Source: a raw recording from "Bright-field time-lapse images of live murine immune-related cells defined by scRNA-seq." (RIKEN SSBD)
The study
The depositors filmed single live mouse cells in bright field, then isolated each with an automated cell picker and profiled it by single-cell RNA sequencing, which gave its type. One set covers three cell lines (T cell, leukemia, hematopoietic progenitor); the other covers primary blood CD4+ T, CD8+ T and B cells.

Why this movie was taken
It is one of many recordings pairing a cell's appearance over time with its sequencing-defined type; it was not chosen for any event and may be uneventful. This cell was assigned to the hematopoietic progenitor line; the file name suggests the three lines were imaged as a mixture. Single panel, greyscale transmitted light, Nikon Ti2-E, 20x objective, one focal plane. No stain or reporter: brightness is optical contrast and depends on focus. 30 frames, 1 min apart, 0 to 29 min. The field is 32 x 32 µm, enlarged 4x from 100 x 100 px (0.08 µm per pixel as shown), with fixed contrast and no frames dropped or averaged. The crop appears re-centred on the cell in each frame (inferred), so travel cannot be read. No treatment or control is recorded; medium, temperature and substrate are unknown.

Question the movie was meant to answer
What do this cell's outline, size, surface and internal texture look like in bright field, and do they change over 29 min?

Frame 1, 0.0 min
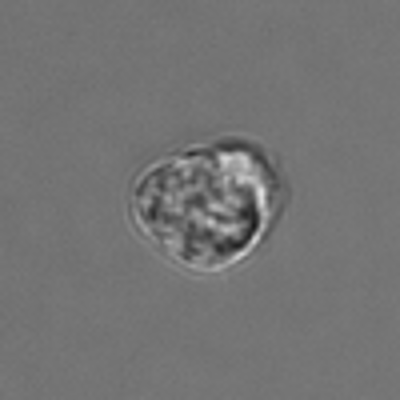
This is a single living mouse blood progenitor, assigned by its later RNA profile to the hematopoietic progenitor line. Progenitor lines of this kind generally grow in suspension. They have a large nucleus, a thin shell of cytoplasm packed with mitochondria and vesicles, and an actomyosin cortex under the membrane. Cortical tension rounds the cell up, while local actin assembly, or pressure that pushes membrane off a weakened cortex, makes it bulge. Filming it undisturbed asks how much of this shape and texture is stable and how much is remodelled over minutes, so that appearance can be set against transcriptional identity.

At the start the cell is intact and already polarised in shape. Its body is about 11-12 µm across, slightly tapered on one side, with a smooth, sharply bounded membrane over most of its edge. On the opposite flank, a smoother shoulder stands out beyond the granular body, and a faint, thin margin continues along that side. This is probably a bleb or a broad, organelle-poor protrusion, though part of the cell lying out of focus could look similar. The coarse mottling inside reflects differences in refractive index among organelles and possibly chromatin; without a stain, the nuclear border cannot be identified. One frame cannot show whether the shoulder is growing, retracting or fixed.

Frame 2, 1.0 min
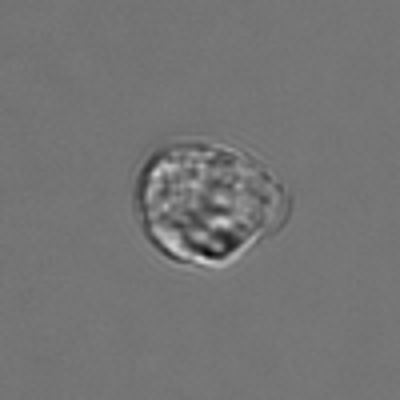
The progenitor reshapes its whole outline within one minute at nearly constant size, about 12 by 10.5 µm, so its form is actively held or freely turning rather than fixed. The bulging shoulder is no longer visible, and the flank that was tapered is now broadly rounded. The taper now lies on the side that carried the faint margin, where a thin, organelle-poor cap extends 1-2 µm beyond the granular body. Next to it, the edge has straightened and meets the neighbouring membrane at a blunt corner.

Actomyosin could do this quickly: contraction pulls a bleb back in and flattens the cortex, while pressure or new actin pushes membrane out elsewhere. In other cells a bleb expands in about 10-30 s and retracts over 1-2 min (PMC4632591), so one minute is just enough for retraction, and the expansion itself falls between frames. However, the internal mottling is also completely rearranged, so a loosely attached cell may have rolled or tilted, presenting the same protrusion from another angle. The corner favours some real deformation, but one interval cannot separate the two.

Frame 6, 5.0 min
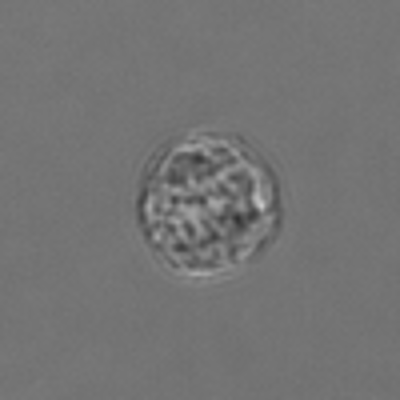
The progenitor keeps remodelling one flank, then settles into a rounder form. The side that carried the thin cap stays the active side: the cap persists at 2 min, is reduced to a slight bulge at 3 min, and gives way to two low bumps at 4 min. By 5 min the corners have gone and the cell is nearly circular, about 11 µm across, with a clear margin of 1-1.5 µm still beside the granular body there.

A protrusive side that holds its place while its shape changes each minute favours real cortical deformation over free rolling, though the internal mottling still rearranges at every step and some tilting remains possible. Probably the cortex is weaker or actin assembly stronger on this flank, so small blebs or ruffles form and are pulled back, while tension elsewhere rounds the cell. The softer edge at 5 min suggests a focus shift, which could exaggerate the rounding. Diameter gives no sign of sustained swelling or shrinkage.

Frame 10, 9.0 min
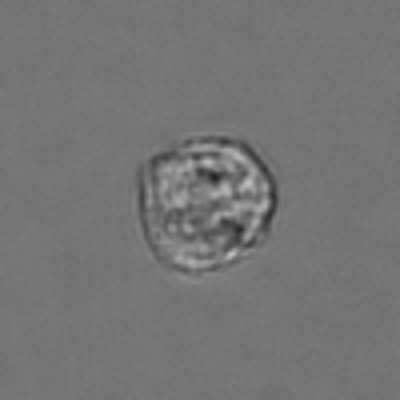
The progenitor leaves its round form and deforms on the flank opposite the one that had been active, so its protrusive side is not fixed. At 6 min a finely textured, granule-poor zone up to about 2 µm wide lines this new flank. The neighbouring edge flattens at 7 min, the flank juts into a blunt corner at 8 min, and by 9 min it is a nearly straight side ending in a sharper corner with a doubled edge, perhaps a thin membrane fold. The former active side is mostly smooth, apart from a small step low on its edge.

Cortical tension alone would round a suspended cell, so these corners suggest local actin pushing or uneven contraction, probably shifting around the cortex within minutes. This weakens my earlier idea of one persistently weak flank. Rolling could also carry a single protrusive region around, and the interior still rearranges every minute. The darker rim from 7 min probably reflects focus, while diameter stays near 10.5-11 µm, giving no sign of swelling or shrinkage.

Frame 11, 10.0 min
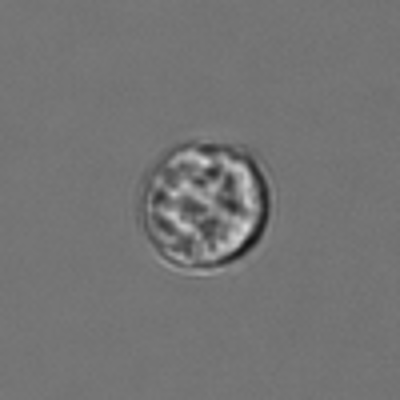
The progenitor pulls in its corners and becomes almost circular within one minute, so the straight side and folded corner at 9 min were short-lived deformations. The flank that carried the doubled edge is now a smooth arc, and the small step on the opposite side has also gone. Evenly distributed cortical tension would produce this shape, probably as local actin disassembles or the actomyosin cortex contracts beneath the protrusions. It is the second return to a round form, after 5 min, which suggests that roundness is the state the cell falls back to between bouts of deformation.

The outline also narrows from about 11 to 10 µm. A flattened cell that rounds up would cover less area without losing volume, so shrinkage need not be involved. The coarser internal mottling and thick, one-sided dark rim suggest altered focus or tilt; they may affect the apparent width and are not evidence of chromatin condensation.

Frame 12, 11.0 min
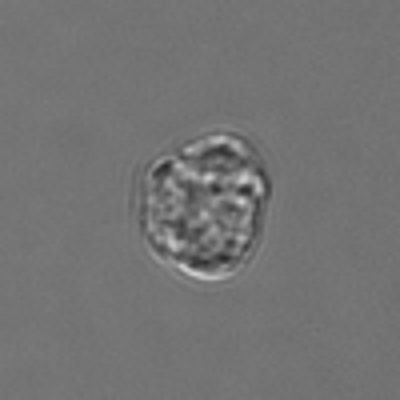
The progenitor breaks out of its round form within a minute, pushing a broad lobe from one pole and a small knob from the flank beside it. The lobe is about 5 µm wide at its base, stands 1.5-2 µm beyond the granular body, and meets the neighbouring shoulder at a sharp notch. The sides have flattened and the cell is now about 11.5 by 10 µm.

A notch beside a rounded lobe would fit a bleb, where pressure lifts membrane off a weakened cortex and the intact cortex at its edge holds back. The lobe's internal structure could instead mean an actin-driven ruffle, or cytoplasm already flowing into an older bleb. Rolling may have brought an out-of-focus protrusion into view, and the finer interior mottling fits altered focus or tilt.

Roundness again lasts no more than a minute or two, so it looks less like the resting state I suggested than a brief pause between protrusions.

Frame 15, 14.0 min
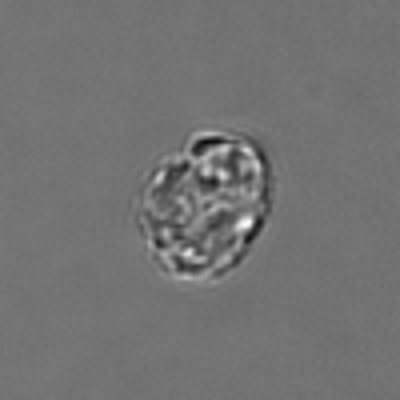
The progenitor pulls back its 11 min lobe, then builds a larger one near the same pole as seen here. By 12 min that pole is a smooth arc while the opposite end tapers. At 13 min the body is a smooth oval with a small knob, about 3 µm wide, at the pole. By 14 min a broad lobe about 6 µm across stands there, and the cell measures roughly 12.5 by 10 µm.

The new lobe carries granular contents, with only a thin clear crescent at its tip, so cytoplasm has probably flowed in behind the advancing membrane. A sharp notch on one side and a faint dent opposite suggest a contractile or less yielding cortex at its base. A young bleb would be clear, so this may be an older, filled bleb or a broad actin-driven protrusion. The knob lay beside what is now the notched edge of the lobe, not at its centre, so it may have widened to one side or been drawn in while a neighbouring patch pushed out; rolling could also have revealed a different region. The one-sided notch alone is not evidence of division, and the sharper, more contrasted interior since 12 min probably reflects focus or tilt.

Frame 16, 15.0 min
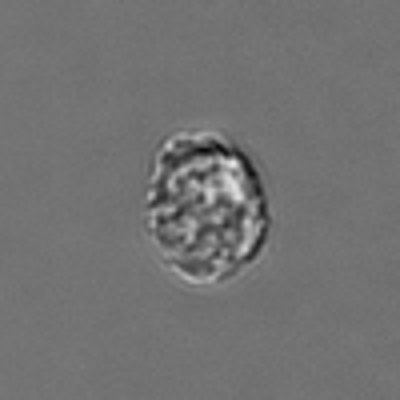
The progenitor erases the notch and merges its lobe into the body within a minute, but does not round up. It stays an oval of about 12.3 by 9.6 µm, so the lobe has probably not just been pulled in. A granule-poor cap, up to about 2 µm deep, now spans the pole and extends down the flank where the notch was, and the granular contents form one rounded mass beneath it.

The cap's edge is uneven, with small bumps continuing along that flank, while the opposite side is smooth. This suggests that protrusion has spread sideways from the lobe, perhaps as actin-driven ruffles. Membrane wrinkling as a filled bleb contracts could look similar, as could a roll that brings another face into view; the interior is rearranged at every step whatever the outline does, so it cannot decide between them. The loss of the notch shows no sign of a progressing division furrow, and the similar length gives no indication of swelling or shrinkage.

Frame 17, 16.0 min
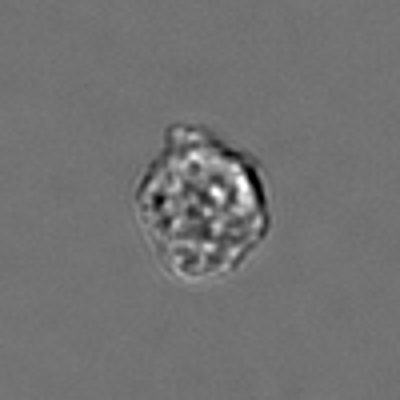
The progenitor narrows its broad cap to a compact knob at the same pole, while the rest of the body rounds out. The knob is about 3 µm wide, stands 1.5-2 µm proud, and has a steep side meeting the body at a sharp angle. The body is now roughly 11 by 10.7 µm, and the bumps along the neighbouring flank have gone. Contraction of the cortex around the cap probably pulled most of it in, leaving a stalled or newly pushed protrusion; a roll could also bring a knob into profile.

A similar knob stood at almost the same place at 13 min, before the lobe, so knobs may come at the end of a bout of protrusion as well as the start. This pole has carried a protrusion in every frame since 13 min, suggesting a protrusive site that lasts minutes while its shape changes. A uropod-like tail is possible, but travel cannot be read.

The opposite half also takes on straighter sides and a blunt corner, so tension is probably still uneven. The coarser interior spots probably reflect focus.

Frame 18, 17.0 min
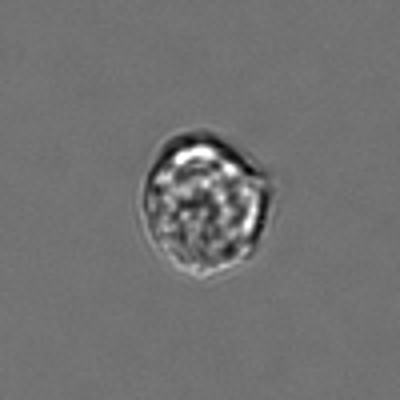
The progenitor loses the knob it had carried at one pole and closes that end into a smooth, broad arc, ending the run of protrusion seen there since 13 min. Retraction by cortical actomyosin would fit, and one minute is long enough for it. The cell does not become round: it now measures about 11.7 by 10 µm, with a blunt point at the opposite end.

One flank that was convex a minute ago now meets the neighbouring arc at a sharp corner, where a faint tip less than 1 µm long stands out between two offset edges. This resembles the folded corner at 9 min, and is probably a small membrane fold or actin-driven ruffle. Protrusive activity may therefore have shifted around the cortex, although a roll could have carried the old knob out of profile and exposed another region.

The protrusive site thus lasted about four minutes, which weakens the idea of a stable uropod. The thick rim and bright crescent inside it probably reflect focus or tilt rather than moved organelles.

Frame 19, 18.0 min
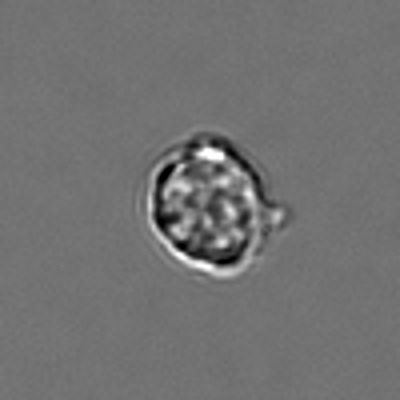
The progenitor pushes out a slender protrusion from the flank that carried the small fold at 17 min, so this side is now its most active. The protrusion stands about 2 µm beyond the granular body, narrows to a small tip, and trails a faint, uneven fringe along the membrane towards the pole that was pointed. Its concave base and ragged fringe fit an actin-driven ruffle or membrane fold seen edge-on better than a bleb, which would usually be rounded and smooth.

The tip lies about 3 µm along the flank from the earlier corner. The fold may have grown and shifted, or a new one may have formed as the first collapsed; a roll could also have swung it into profile.

The former point is now rounded, and a low bump returns at the pole that had smoothed over. The body measures about 11.7 by 9 µm without the protrusion, so it is narrower but not evidently smaller in volume. Internal contrast has climbed to about twice its level at 2-9 min. A change in the cell's height or tilt relative to the focal plane is the likeliest cause, so the coarser interior and altered rim do not show that organelles or chromatin have condensed.

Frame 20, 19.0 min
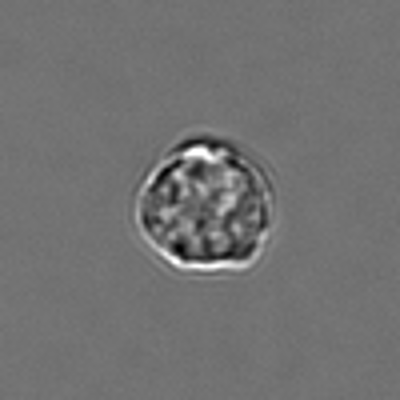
The progenitor draws in the slender protrusion and its ragged fringe within a minute, leaving that flank a smooth arc with one small notch 1-2 µm from where the tip stood. Such rapid, complete loss suits an actin-driven ruffle or fold collapsing back into the membrane, and the notch may be its remnant. A roll could also have carried it out of profile; the mottling changes in every frame and so does not settle this.

The body broadens from about 9 to 11 µm while shortening slightly to about 11 µm. Relaxation of tension across its narrow axis, or a tilt showing a wider face, would explain this without swelling. It still does not become a sphere: the end opposite the low bump flattens into a side nearly 6 µm long, slightly dented and bounded by blunt corners. Local cortical contraction probably holds it flat, although contact with something unseen could do the same.

The bump itself persists as a low, broad cap, so this pole may be resuming protrusion.

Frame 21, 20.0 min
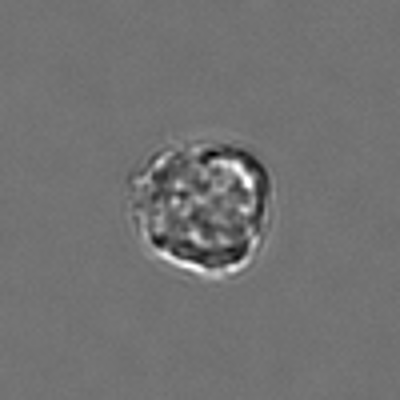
The progenitor shifts its activity to the flank opposite the slender protrusion of 18 min. That side was smooth at 19 min. Its edge is now faint and ragged for about 3 µm, with a granule-poor fringe 1-1.5 µm wide ending in a small tip. Small ruffles or membrane folds would fit this better than one smooth bleb, although part of the edge tilting out of focus could also break up its outline.

The flat, dented side bulges into a blunt convex end, so whatever held it flat lasted less than two minutes in this form. Release of local cortical contraction is probable, but a lost contact or a roll remains possible. The low cap at the opposite pole is no longer distinct, so the resumed protrusion I suggested there did not develop.

A faint step persists near the earlier notch, weakly arguing against a large turn. The cell still measures about 11 µm each way, so its shape changes without evident swelling or shrinkage.

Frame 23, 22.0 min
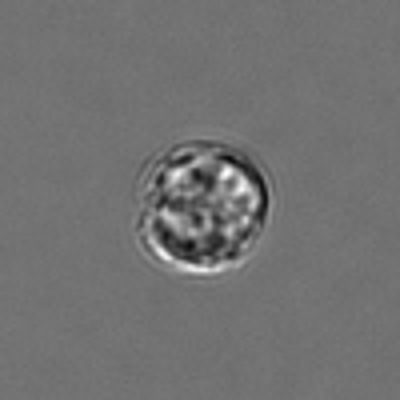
The progenitor deforms once more and then begins to round up. At 21 min it is an angular cell of about 11.5 µm, with blunt corners at both ends joined by straighter sides. In that minute alone a faint, straight thread reaches about 3 µm from the end opposite the ragged flank. It may be a filopodium, which adherent blood progenitors can make (PMC13617278), but it is close to the limit of detection. By 22 min the corners and thread have gone, leaving an outline about 10.5 µm across. Loss of local actin support under the corners, or more even cortical tension, would probably do this within a minute. The smaller profile fits a partly flattened cell becoming taller, without volume loss.

Rounding is incomplete on the flank that turned ragged at 20 min. Its fringe shrinks to a short, faint stretch at 21 min, and at 22 min a small notch and a clear margin up to about 1 µm wide remain beside the granular body. This side therefore probably still holds a weak ruffle or fold, although defocus could blur it. The coarser mottling may reflect a taller cell or shifted focus, rather than organelle change.

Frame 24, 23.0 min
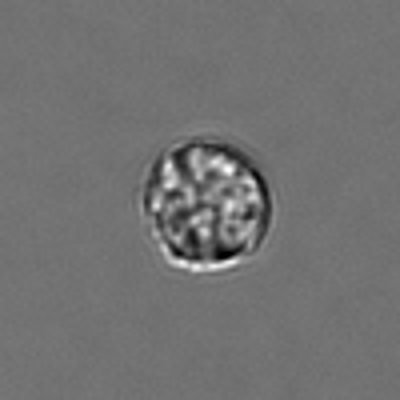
The progenitor stays rounded for a second minute and resolves most of its remaining ragged flank. Its profile is almost unchanged, at about 10 by 10.5 µm, so cortical tension probably still outweighs local protrusion. On the flank that has been ragged since 20 min, a single dark edge replaces the broken fringe and clear margin, as expected if the last ruffle or fold has been drawn back into the membrane. Refocusing or tilt could also have sharpened it.

Smoothing is incomplete. A step just under 1 µm deep remains near the earlier notch, and a smaller one now marks the edge on the opposite side. Between them, one end of the cell is slightly flattened and tapers to blunt shoulders, perhaps because the cortex there contracts unevenly. The bright band along this end is probably refractive, not a new protrusion. The internal mottling rearranges again while the outline holds, so the pattern does not depend on surface deformation; rolling, internal movement or a small shift in focus could each change it.

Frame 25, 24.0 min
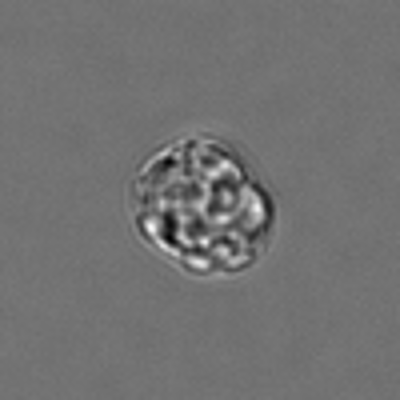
The progenitor ends its two-minute rounded pause with protrusion at several sites at once. A rounded lobe, about 4.5 µm wide and 1-1.5 µm high, bulges from one flank with a sharp notch at its base. Two lower bumps, each 2.5-3 µm wide, line the end that was flattened and tapered at 23 min, and a faint fringe fills the gap between lobe and bumps.

The lobe's notch lies close to the smaller step seen at 23 min, so that step may have marked the cortex where membrane later lifted. Rounded, scalloped contours fit several small blebs driven by pressure; broad actin ruffles could look similar, and a roll could expose another face. The older step also remains on the opposite flank, beside an edge that has turned faint again, weakly arguing against a large turn.

The profile widens to about 11 µm, within its earlier range. Repeated retraction without progressive shrinkage gives little support for apoptotic blebbing.

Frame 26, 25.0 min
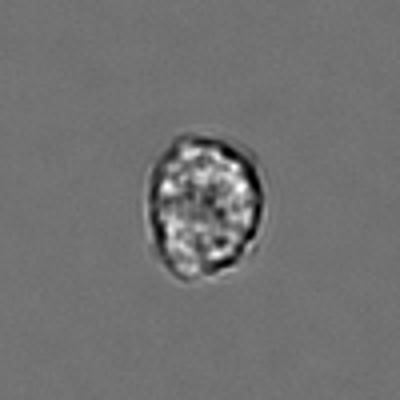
The progenitor withdraws its lobe and paired bumps within a minute, but elongates instead of rounding up, to about 11.7 by 9 µm. The flank that bore the lobe is now a smooth arc with only a faint flap less than 1 µm high near its lower end. Small blebs could be reabsorbed this quickly as actomyosin reassembles beneath them, and squeezing around the cell's waist would lengthen it.

The end that carried the bumps narrows to a blunt tip 2-2.5 µm wide, set off from the adjoining arc by a small step. Granular contents reach into the tip, so it is probably a drawn-out part of the body or a filled protrusion rather than a new, clear bleb. A low shoulder also marks the opposite end.

A roll onto a narrower face remains possible. The projected area is close to that of the rounded cell at 23 min, giving no clear sign of shrinkage. The thicker rim and finer mottling probably reflect focus or tilt.

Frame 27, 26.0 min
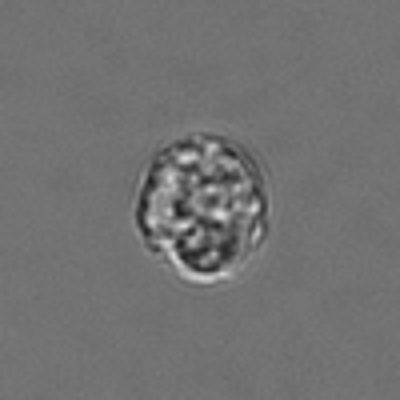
The progenitor relaxes its squeezed, elongated shape and broadens from about 9 to 10.5 µm, while its length stays near 11.5-12 µm. Less tension around the waist or slight flattening would do this without swelling, as would a roll onto a wider face, and the size stays within its earlier range.

The narrow tip gives way to a rounded end about 5 µm wide, still packed with granular contents. A sharp step sets it off from one flank, whose membrane stops in a small overhanging lip. The end may be a filled protrusion pushing past a stiffer cortex, or the body may have been drawn in beside it.

On the other flank, the faint flap of 25 min is now a clear pocket about 1 µm wide and 2.5 µm long. Its nearly unchanged position suggests that one small bleb or membrane fold has grown there, and argues weakly against a large turn. The bright band bordering the end may be refractive or a thin clear cap, and the coarser mottling probably reflects focus.

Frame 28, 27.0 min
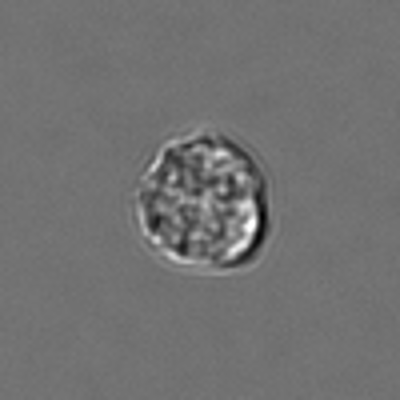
The progenitor takes in the filled end and the side pocket within a minute and becomes rounder, about 10.3 by 11 µm. The step and overhanging lip have gone, and the granular contents now fill a broad, smooth arc where that end stood out. Cortical contraction drawing the protrusion back while its contents flow into the body would probably do this. The clear pocket, followed from 25 min, was thus a bleb or fold lasting about two minutes, unless a roll carried it out of profile.

Rounding is again incomplete. The opposite end, smoothly curved at 26 min, now rises to a low, blunt peak, and beside it the edge breaks into two nearly straight stretches of about 3 µm, ending in a slight notch. Local contraction or weak new ruffles could make these facets, so activity has probably shifted to the other end.

The thick rim and bright inner crescent on the former pocket side resemble those at 17 min and probably reflect focus or tilt, as may the finer mottling.

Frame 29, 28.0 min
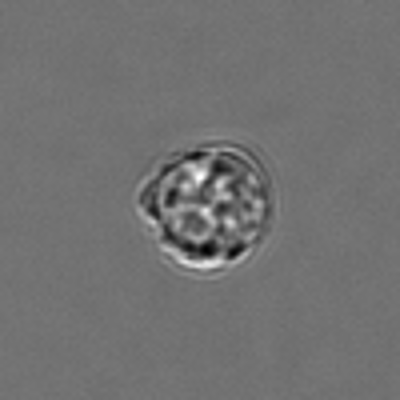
The progenitor rounds its body and pushes out one small protrusion beside it, so rounding and protrusion can occur together. The blunt peak and straight facets of 27 min have gone, leaving a nearly circular body of about 9 by 10 µm. From one flank, a blunt, granule-poor wedge about 4 µm wide at its base now stands 1.5 µm proud. It lies close to the slight notch at the end of the facets, so weak activity there has probably focused into one site as the neighbouring cortex contracted.

The clear wedge, with granular contents still held behind a smooth border, fits a young bleb lifting off the cortex. Its angular tip would also suit a small actin-driven ruffle, and a roll could have brought it into profile.

A doubled edge on the opposite upper arc may be a thin clear margin or just refraction. The coarser mottling, including a ring about 3 µm wide, probably reflects focus or tilt; without a stain, the ring cannot be called a vacuole or nucleolus.

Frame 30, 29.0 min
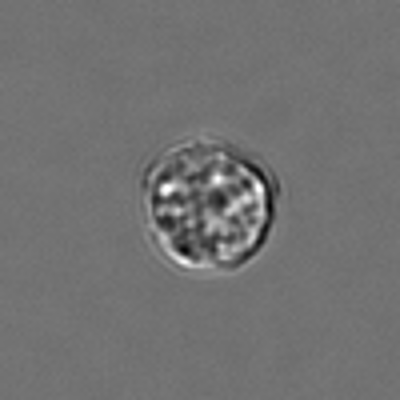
The progenitor takes in or flattens its clear wedge within a minute and ends the recording nearly round, about 10.2 by 10.4 µm. A faint, granule-poor margin up to about 1 µm deep now runs from just beside the wedge's former site over the adjoining end, where it rises to a tiny peak. The wedge has probably been pulled in while weaker ruffling spread along the neighbouring cortex, although a roll could present it face-on. A thin flap about 0.5 µm high on the opposite flank and a slight notch at the far end show that rounding is again incomplete. The wider profile fits slight flattening or tilt, and the thick one-sided rim probably reflects focus.

Across 29 min, the cell's size stays near 10-12 µm while its outline changes almost every minute, with no division, lasting swelling or progressive shrinkage. Its interior has kept a higher contrast, about 1.7 times the 2-9 min level since 16 min, most likely because the cell sits differently in the focal plane. This fits a living cell whose cortex keeps protruding and retracting, but rolling cannot be excluded, and the changing internal mottling cannot be assigned to organelle movement.

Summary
The progenitor appears to balance cortical tension, which rounds it, against local protrusion. In other cells, actomyosin generates this tension, while actin assembly pushes out ruffles and pressure lifts blebs off weakened cortex; such blebs expand in about 10-30 s and retract over 1-2 min (PMC4632591). Neither process is labelled here, so assigning them to this cell is a guess.

The cell begins with a broad shoulder (0 min), which is gone by 1 min, and remodels one flank until it rounds up at 5 min. It becomes angular by 9 min and nearly circular at 10 min, then pushes out a notched lobe at 11 min. One pole carries a changing knob, lobe or cap from 13 to 16 min. A slender, ragged protrusion follows at 18 min and is gone at 19 min. After rounding at 22-23 min, the cell forms a lobe and two bumps together at 24 min, elongates at 25 min and ends nearly round at 29 min. Most individual protrusions are seen in only one to three frames, so frames a minute apart miss much of their growth and retraction. The cell shows no division, progressive shrinkage or lasting swelling.

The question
The movie answers this partly. It is clear about outline and size: the body is rounded to oval, mostly 10-12 µm across with shorter extremes near 9 µm, and its outline changes almost every minute without a size trend. The surface alternates between mostly smooth (10, 23 min) and lobed, notched or ragged (11, 14, 18, 24 min), although rolling could account for some changes. Internal texture is answered poorly. Its contrast does change: it is low at 2-9 min, rises to about twice that level at 18 min and stays about 1.7 times higher on average from 16 min. Three other cells show no such shared rise, so a change in this cell's height or tilt is more likely than illumination, and a real change inside it cannot be excluded. The mottled pattern is lost within a minute: consecutive frames match hardly better than frames 12 min apart. The same holds in two other progenitors and a spread leukemia cell, so the loss is neither peculiar to this cell nor good evidence that it rolls. A single focal plane cannot separate organelle movement from tilt or defocus. One cell also cannot show what is typical: one of the other progenitors turns from angular to smooth and round within about 6 min, and the other is larger and stays lobed or angular in much of its recording.

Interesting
First, one pole stayed protrusive from 13 to 16 min while individual shapes came and went, and a low bump returned there at 18-19 min. The knobs at 13 and 16 min stood at almost the same place, with the 14 min lobe centred to one side. This could be a short-lived polarity site. I am moderately confident in the persistence, but not in its cause. Imaging F-actin and myosin in 3D, with a surface mark to track rolling, would test it.

Second, protrusions took different forms: a ragged, slender one at 18 min and rounded, scalloped ones at 24 min. The cell may switch between actin-driven ruffles and pressure-driven blebs. Confidence is low to moderate. Imaging membrane and actin every few seconds would show whether membrane separates from cortex, and Arp2/3 or myosin inhibitors should affect the two types differently.

Third, the cell rounded more than once, at irregular intervals. It came closest to a circle at 10 and 23 min; at 5, 22 and 29 min rounding was less complete, with clear margins still beside the body. These could be pulses of whole-cell contraction or moments of weak protrusion. I am fairly sure of the two clear roundings, but not of a mechanism or rhythm. Longer volumetric recordings with a myosin or RhoA-activity reporter would distinguish them.

